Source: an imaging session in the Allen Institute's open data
# Inhibitory cells in visual cortex keep responding to a picture that has stopped changing

A motionless pattern might be expected to fade from the visual cortex within a second or two. In this mouse, the inhibitory cells did something else. They gave a brief burst when a new striped pattern appeared, and then their activity kept pulling apart for seconds according to where the black and white bars lay. Just after a change, 13% of the cells distinguished two patterns of the same orientation. Six seconds later, 79% did, although the slowness of the calcium signal exaggerates this growth. The mouse had no use for this detail: it answered in a third of a second, and bar position did not affect its reward.

The mouse also stopped doing the task after 24 minutes, which allowed the same cells to be compared during work and after it. The burst and the preference for bar position carried on. A widespread dip in inhibitory activity that had followed its answers disappeared. And a third of the cells nearest the brain's surface had already quietened, typically about four minutes before the mouse gave up.

## The circuit and the experiment

Inhibitory neurons are a minority of cortical cells, but they control how strongly the excitatory majority responds. Other work divides them into families. Parvalbumin cells inhibit cell bodies, somatostatin cells inhibit dendrites, VIP cells mainly inhibit other inhibitory cells, and layer 1 cells act on the dendritic tips where feedback from other areas arrives. Here all families carried the same calcium indicator, jGCaMP8s, so any family name given to a cell below is a guess.

The recording follows 400 cells in the primary visual cortex of one adult male mouse for an hour. They lay in eight planes, from layer 1 at 36 µm down to 318 µm, around the top of layer 4. Activity is given as the percentage change in a cell's fluorescence (ΔF/F), and differences in activity as percentage points.

The mouse was at the first stage of the Allen Institute's change detection task in which it must earn its water. A static grating fills the screen, its orientation switches by 90 degrees, and a lick within a second is rewarded. Licking early postpones the switch. Each orientation comes in two versions, which by the published protocol have their black and white bars exchanged (Groblewski et al., 2020). I call these versions twins. There were 219 changes, and each grating stayed for 7 to 96 seconds, typically 11, with no blank in between.

The mouse knew the rule. It licked within a second of 76 of the first 79 changes, with a median delay of 0.31 s, where its spontaneous licking would have caught 37%. It then nearly stopped licking for 11 minutes. In the last 26 minutes it touched the spout often, but mostly without regard to the screen. I count these touches as licks, although they were briefer than its earlier licks and may have been another movement. Only 28 of the final 140 changes drew a prompt lick. Running, pupil size, gaze and water delivery were not available, and that limits several explanations below.

## 1. The response to bar position grows for seconds

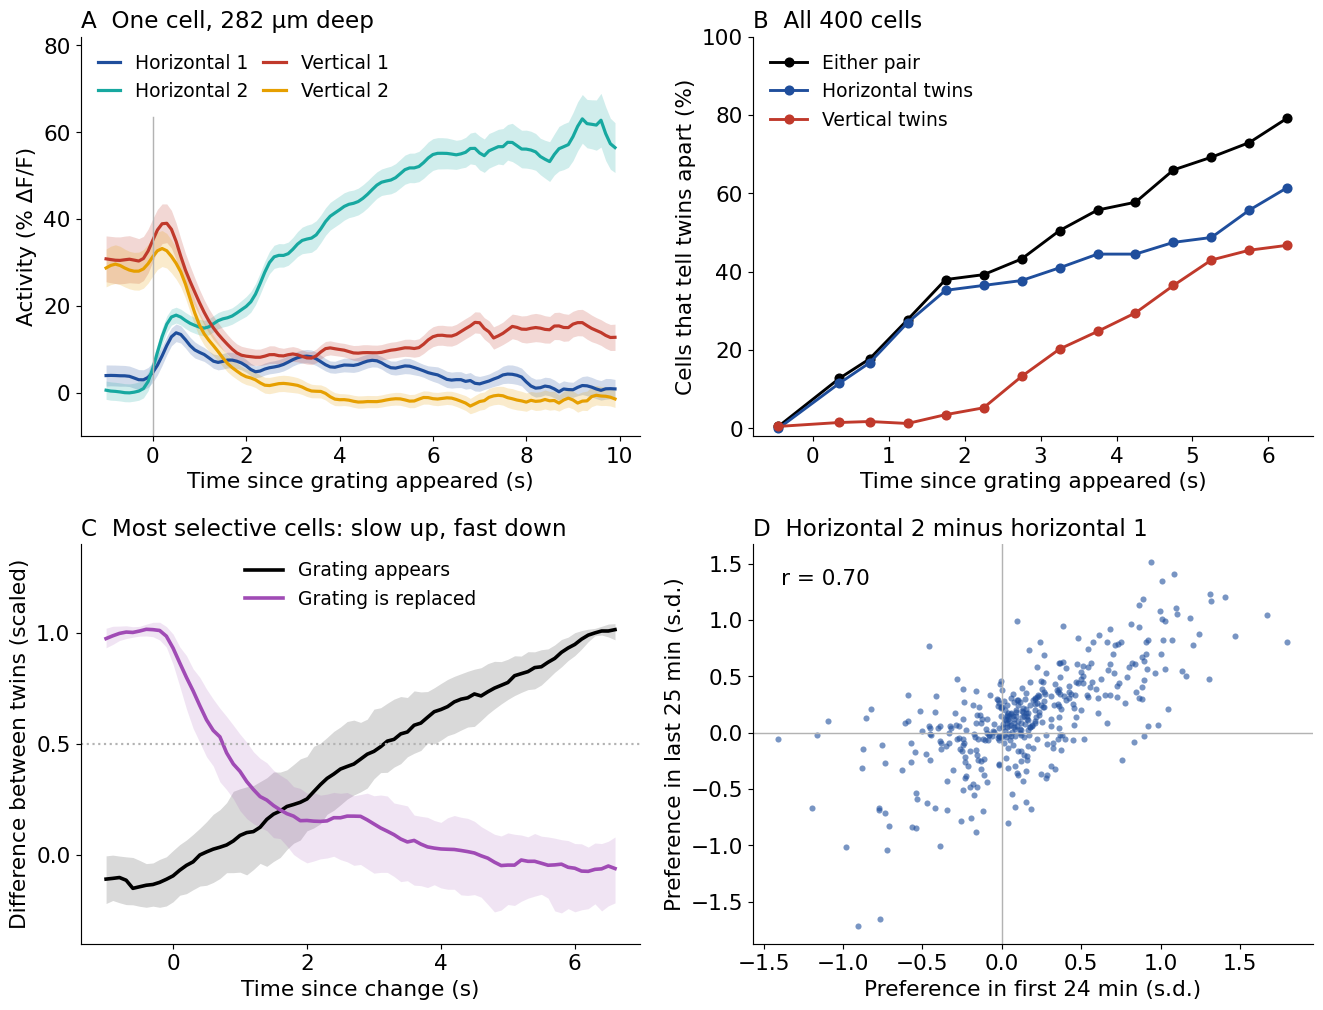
The cell in panel A shows the effect plainly. It responds modestly to the arrival of either horizontal grating. Under one twin it then sinks back, while under the other it climbs for six seconds to about 55% ΔF/F and stays there. Its high starting level before the vertical gratings is what remains of that climb.

Across the population, 51 cells told at least one pair of twins apart in the first 0.6 s, 202 did so at three seconds and 317 at six (panel B). Over that time the root-mean-square difference between horizontal twins grew from 4 to 14 points, and between vertical twins from 2 to 11. At six seconds both exceeded the difference between the two orientations, which was 9 points. In the median cell, all three differences were about half as large. The signal also lasted. Twenty seconds into a grating, the population still identified the correct twin on 38 of 39 occasions.

The late response is more than an enlarged copy of the early one. At one second, 80 of the 108 cells that separated the horizontal twins favoured the first. At six seconds, 212 of 246 favoured the second. Of 78 cells selective at both times, 33 reversed their preference, all in that direction.

Calcium accumulates slowly, and that explains part of the growth. Spiking inferred from the fluorescence shows its largest twin difference at the onset. Allowing for a one-second calcium decay cuts the growth to about 1.7-fold, and a two-second decay would nearly remove it. The information is also available early: the population as a whole identified the horizontal twin on 95% of trials within 0.6 s, and the vertical twin on 76%. But in the 146 most selective cells, the difference took a median of 3.0 s to reach half its six-second size and only 0.8 s to halve once the grating was replaced (panel C). A sluggish indicator alone should make the fall about as slow as the rise.

The growth also appeared on trials without licking, and it survived, somewhat reduced, when the main fluctuations shared across cells were discounted. With the glow of surrounding tissue fully subtracted, 298 cells remained selective at six seconds. Selective cells within 50 µm of each other preferred opposite twins in 28% of pairs, about as often as distant cells, which argues against a local blood-flow artefact.

The probable origin is that this small patch of cortex views a small part of the screen, so exchanging the bars changes the light falling on most of its inputs at once. That would explain why so many cells favour the same twin. The slow climb has a precedent: parvalbumin and VIP cells gradually increase their responses during ten seconds of a drifting grating (Heintz et al., 2022). My guess is that cells held down by a new pattern are released as their own inhibitors tire. Slow adaptation in the retina, or a pupil or gaze response specific to each pattern, could also contribute.

## 2. Cells keep their preference after the mouse quits

Each cell's preference between horizontal twins, measured 4 to 6.5 s into the grating, was much the same in the first 24 minutes as in the last 25 (panel D). The correlation across cells was 0.70, where measurement noise alone would allow about 0.85. Of 108 cells with a clear early preference, 102 leaned the same way at the end and none clearly reversed. Orientation preference was similarly stable, at 0.71. Preference between vertical twins looked less so, at 0.52, although that gap is within sampling error.

The population pattern from the working period identified the twin in the last period with 100% accuracy for horizontal gratings and 98% for vertical ones. The slow signal therefore needs neither reward nor task performance. It probably reflects fixed connections from a particular part of the visual field.

## 3. The burst at a change is strongest in deeper cells and ignores the outcome

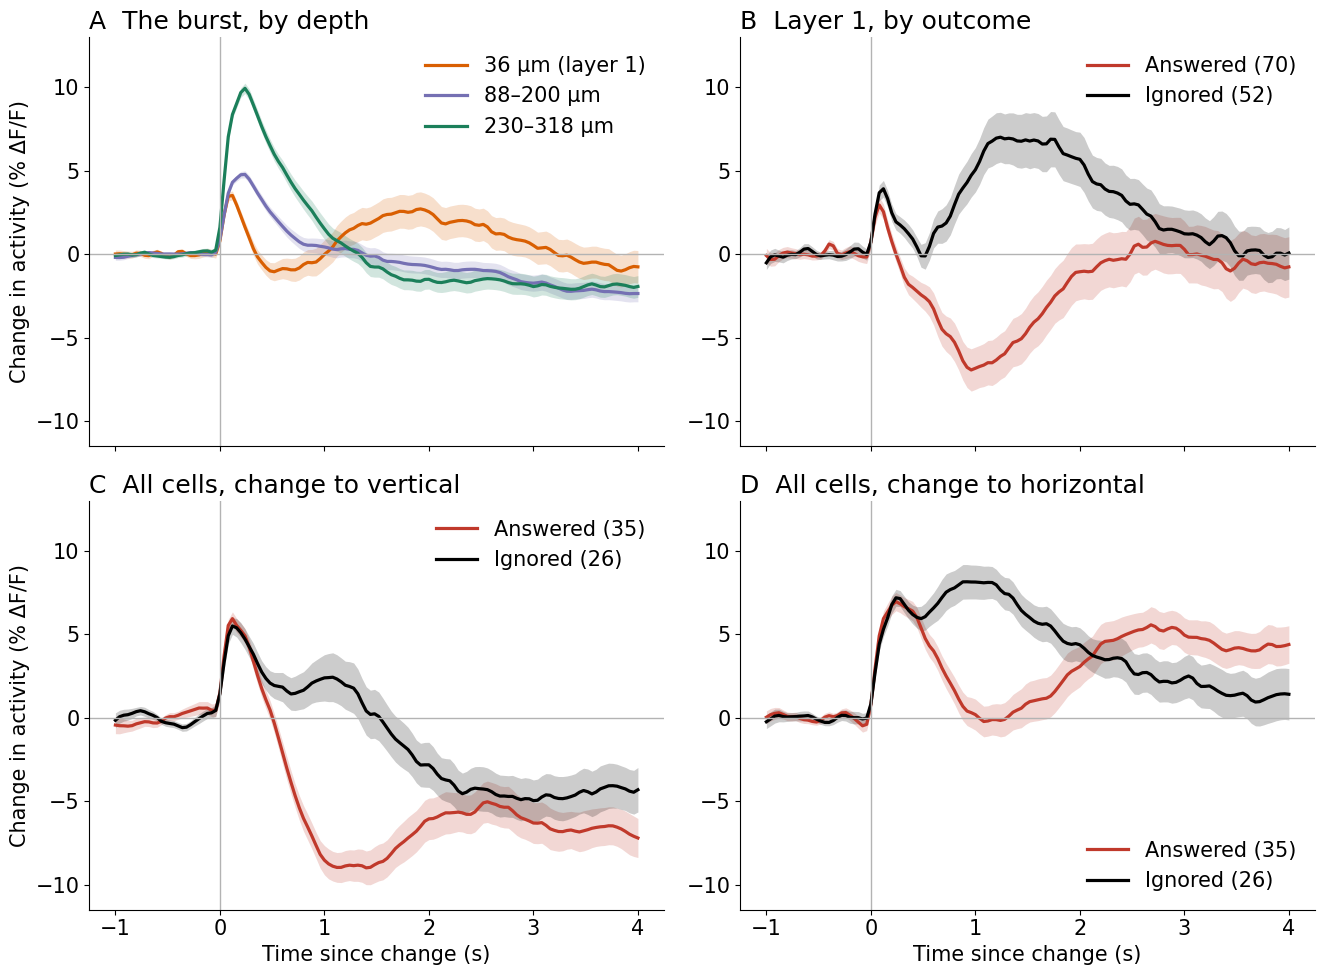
A change raised activity in 254 cells and lowered it in 60 during the first 0.6 s. The rise began within about a tenth of a second, well before the usual lick. Between 230 and 318 µm, 73% of cells were excited and 9% suppressed, and the average peaked at 9.7 points after 0.24 s (panel A). In the top two planes only 45% were excited, and 30% were suppressed. The surrounding tissue also brightens at a change, and subtracting its glow in full leaves about 180 excited cells, still commonest at depth.

This gradient fits known anatomy, since visual input from the thalamus arrives most densely in and just above layer 4. The mix of inhibitory families also changes with depth and may contribute.

The layer 1 plane gave only a blip of 3.6 points at 0.1 s, and what followed depended on the mouse (panel B). After ignored changes these cells rose in a second, slow wave of 7 points that peaked near 1.3 s and may reflect feedback or arousal. After answered changes they instead fell by 7 points.

The average burst was the same whether or not the mouse acted. In the first 0.3 s it measured 5.2 points on 70 answered changes and 5.1 on 52 changes ignored during the quiet spell (panels C and D). When this mouse stopped responding, the news of each change was still reaching its visual cortex at full strength.

## 4. While the mouse works, its answers are followed by a broad drop in inhibitory activity

The two kinds of trial parted just after the time of the first lick. On ignored changes, activity rose in a second hump and stood on average 4.4 points above its starting level at 0.8 to 1.6 s. On answered changes it fell to 4.1 points below. The trough came at 1.1 s, and the gap had closed by about 2.5 s, shortly after the licking usually ended. Comparing like gratings, 280 cells were less active after answered changes and only 8 were more active. The dip reached all depths.

The dip rode on top of the visual response. After a change to vertical, activity stood at −8.5 points when the mouse answered and +1.5 when it did not (panel C). After a change to horizontal, the values were +0.4 and +7.4 (panel D). Answered changes were thus 7 to 10 points lower for both orientations, but only vertical gratings took the cells below their starting level.

Brief licking alone does not cause it. During the working period, 222 bouts between changes left activity almost unchanged, at +0.4 points, although they typically held two licks against ten after a change. Answered and ignored trials came from different parts of the hour, but the contrast was already present across the moment of quitting: the last 19 answered changes gave −2.2 points and the first 21 ignored ones +4.0. In the last 26 minutes, however, 18 changes that drew a prompt lick differed by less than a point from 42 comparable ones that drew none. Many of those late licks may have been accidental, so the dip is established only for the period of steady work.

In an auditory task, reward activated 83% of task-responsive VIP cells across the cortex (Szadai et al., 2022), and no comparable group stands out here. The pattern is closer to that of parvalbumin cells in whisker cortex, which give the same first response on hits and misses and then fire less on hits (Sachidhanandam et al., 2016). My best guess is that the mouse stopped running in order to drink. Many inhibitory types in visual cortex are more active during running (Bugeon et al., 2022), so a pause would withdraw drive from most of them together. Without a running record, this session cannot separate a pause from a true reward signal.

## 5. Cells near the surface quieten before the mouse stops

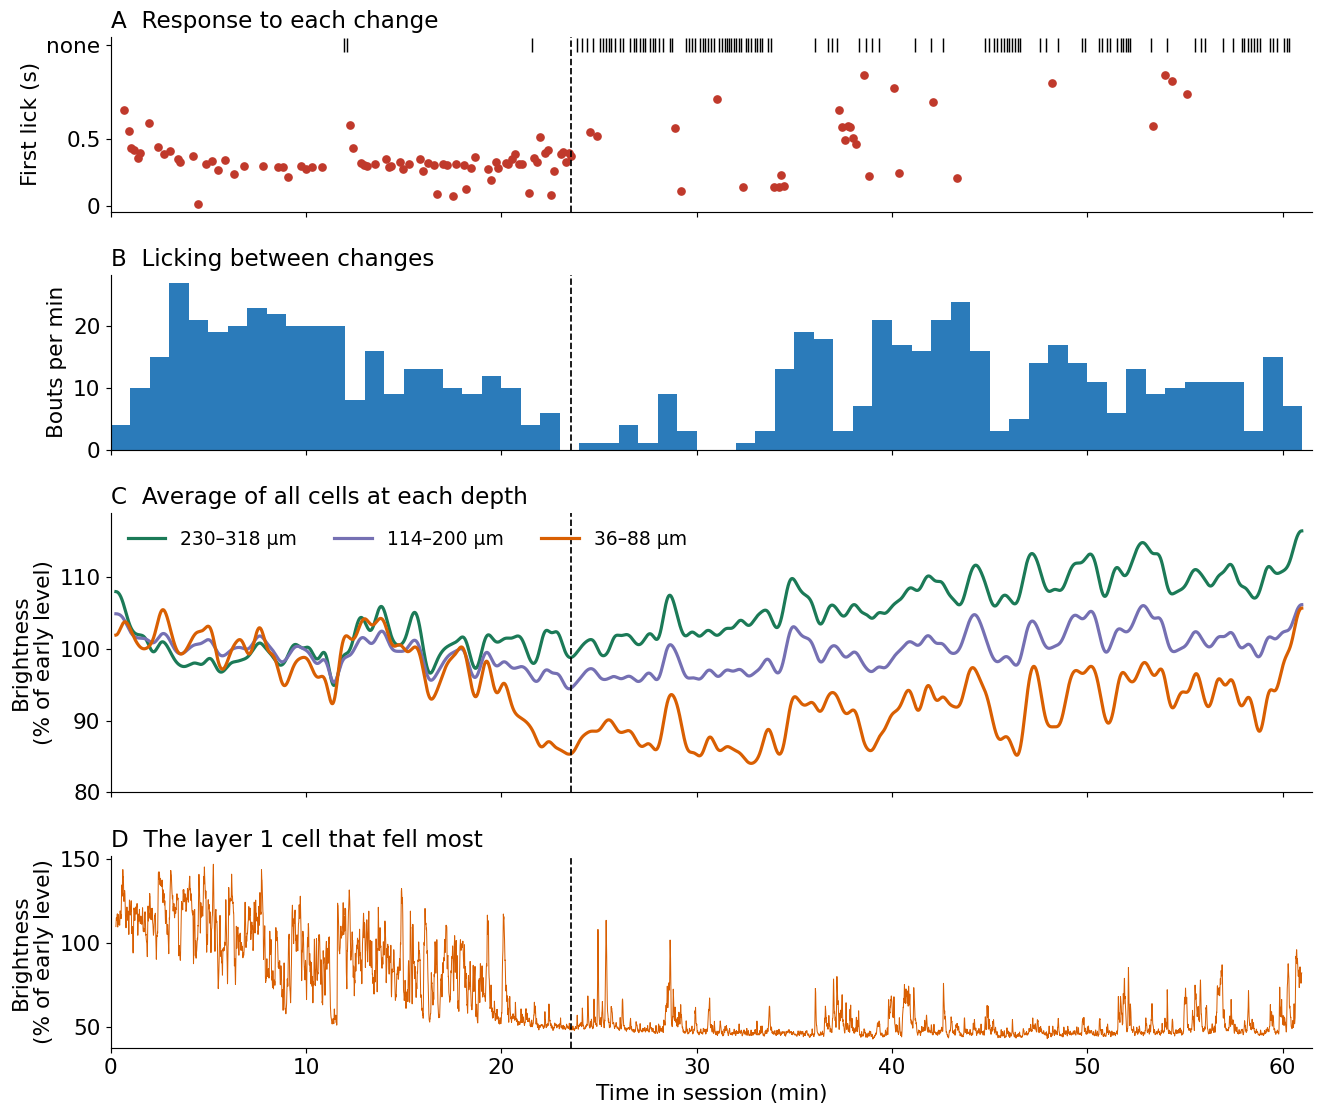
The dashed line marks the end of steady performance, at 23.6 minutes. Shortly before it, the most superficial cells dimmed while the deep ones held steady (panel C). Between the first 17 minutes and minutes 20 to 34, 32 of the 99 cells at 36 and 88 µm lost more than 15% of their brightness. So did 7 of 136 cells at middle depths, and none of the 165 deepest. The affected superficial cells typically went from nearly continuous activity to isolated bursts (panel D shows an extreme case). Their falls, often gradual, were centred between minutes 14 and 22, with a median of 19.4.

The mouse's accuracy gave no warning, for it answered 19 of its last 20 changes (panel A). What fell along with the cells was its impatience. Bouts of licking between changes dropped from 17 a minute early on to 5.5 a minute in those final minutes (panel B). When the mouse later touched the spout often again, without returning to steady work, 23 of the 32 stayed low.

Drift of the tissue is a real rival. Cells at the image borders did fade from view and are not counted, the deep cells brightened by about 7% late in the hour, and the resting glow of the 32 fell by 10%. However, drift should dim a cell without changing the pattern of its activity. It should also bring some cells into focus, yet no superficial cell brightened by 15% as these dimmed. And when the gratings ended, the 32 briefly returned to a median of 103% of their early brightness, so they were still in view and able to respond.

Inhibitory types that send their axons into layer 1 tend to be the most active during arousal (Bugeon et al., 2022), and layer 1 cells give prolonged inhibition to the dendrites of excitatory cells (Abs et al., 2018). These cells may therefore track a thirst-driven arousal that wanes before performance does. That is a guess from a single transition in one animal.

## 6. Ten cells respond hugely, and several run against the rest

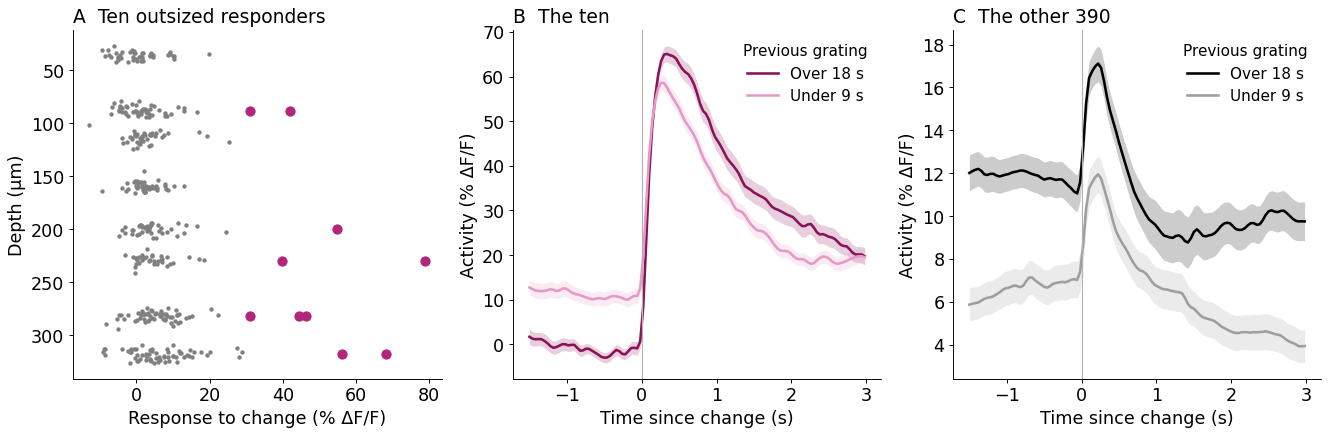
The median cell rose by 3 points at a change. Ten cells, the far tail of a continuous distribution, rose by 31 to 79 points, and each did so on at least 92% of changes. Eight lay at 200 µm or deeper (panel A).

They were unusual in other ways too. Between changes, seven of the ten tended to be quiet when the population was active, which was true of only 16 of the other 390 cells. The tendency was weak, with correlations of −0.1 to −0.3, and only four kept it once their average responses to the gratings were discounted. During gratings that lasted more than 21 s, the ten declined by 13 points between about the fifth and eighteenth seconds, while the rest climbed by 5. That climb came entirely from vertical gratings, under which it reached 9 points. In the ten seconds after the last grating left the screen, a single event, nine of the ten became less active, whereas 73% of the other cells became more active.

This resembles the known opposition between somatostatin cells, which high-contrast gratings drive, and VIP cells, which the same gratings suppress (Millman et al., 2020). Somatostatin cells inhibit most other inhibitory families. If some of these ten belong to that family, their decline could be what releases the others during a long vertical grating. The recording shows only the opposition, and a shared change in arousal could produce it without any direct connection.

## 7. The previous grating sets the starting level and leaves a trace

A long look at one grating might be expected to enlarge the response to the next. For most cells it did not. Their burst was 3.5 points after gratings shorter than 9 s and 3.3 after gratings longer than 18 s. What differed was the level it started from, 7% against 12% ΔF/F (panel C). The ten outsized cells stepped up by 43 points after a short grating and 61 after a long one, mostly because they began lower (panel B). Gratings lasted long when the mouse licked early, so elapsed time and restlessness are entangled here.

The identity of the old grating also lingered. Its own activity pattern had shrunk to about a third just over a second after the change and was almost gone after four. Yet six seconds into the new grating, the population still revealed which twin had come before on 82 to 84% of trials, where shuffled histories rarely exceeded 63%. Because this trace no longer resembled the old response, leftover calcium is an unlikely source. It is more probably an aftereffect of adaptation, in which inputs that lay under a white bar respond differently to the next pattern from inputs that lay under a black one.

## What this suggests about the circuit

In this mouse, inhibitory activity ran on three timescales. A burst lasting about half a second marked each change, whatever the animal did about it. A slower pattern, building over seconds, described the layout on the screen and kept a trace of the previous one. Over minutes, a third of the cells nearest the surface quietened, perhaps following the animal's eagerness. The later training stages show each picture for only a quarter of a second, so they would largely hide the middle timescale. Whether this slow inhibition makes an unchanging scene fade for the excitatory cells is an open question, because those cells were not recorded.

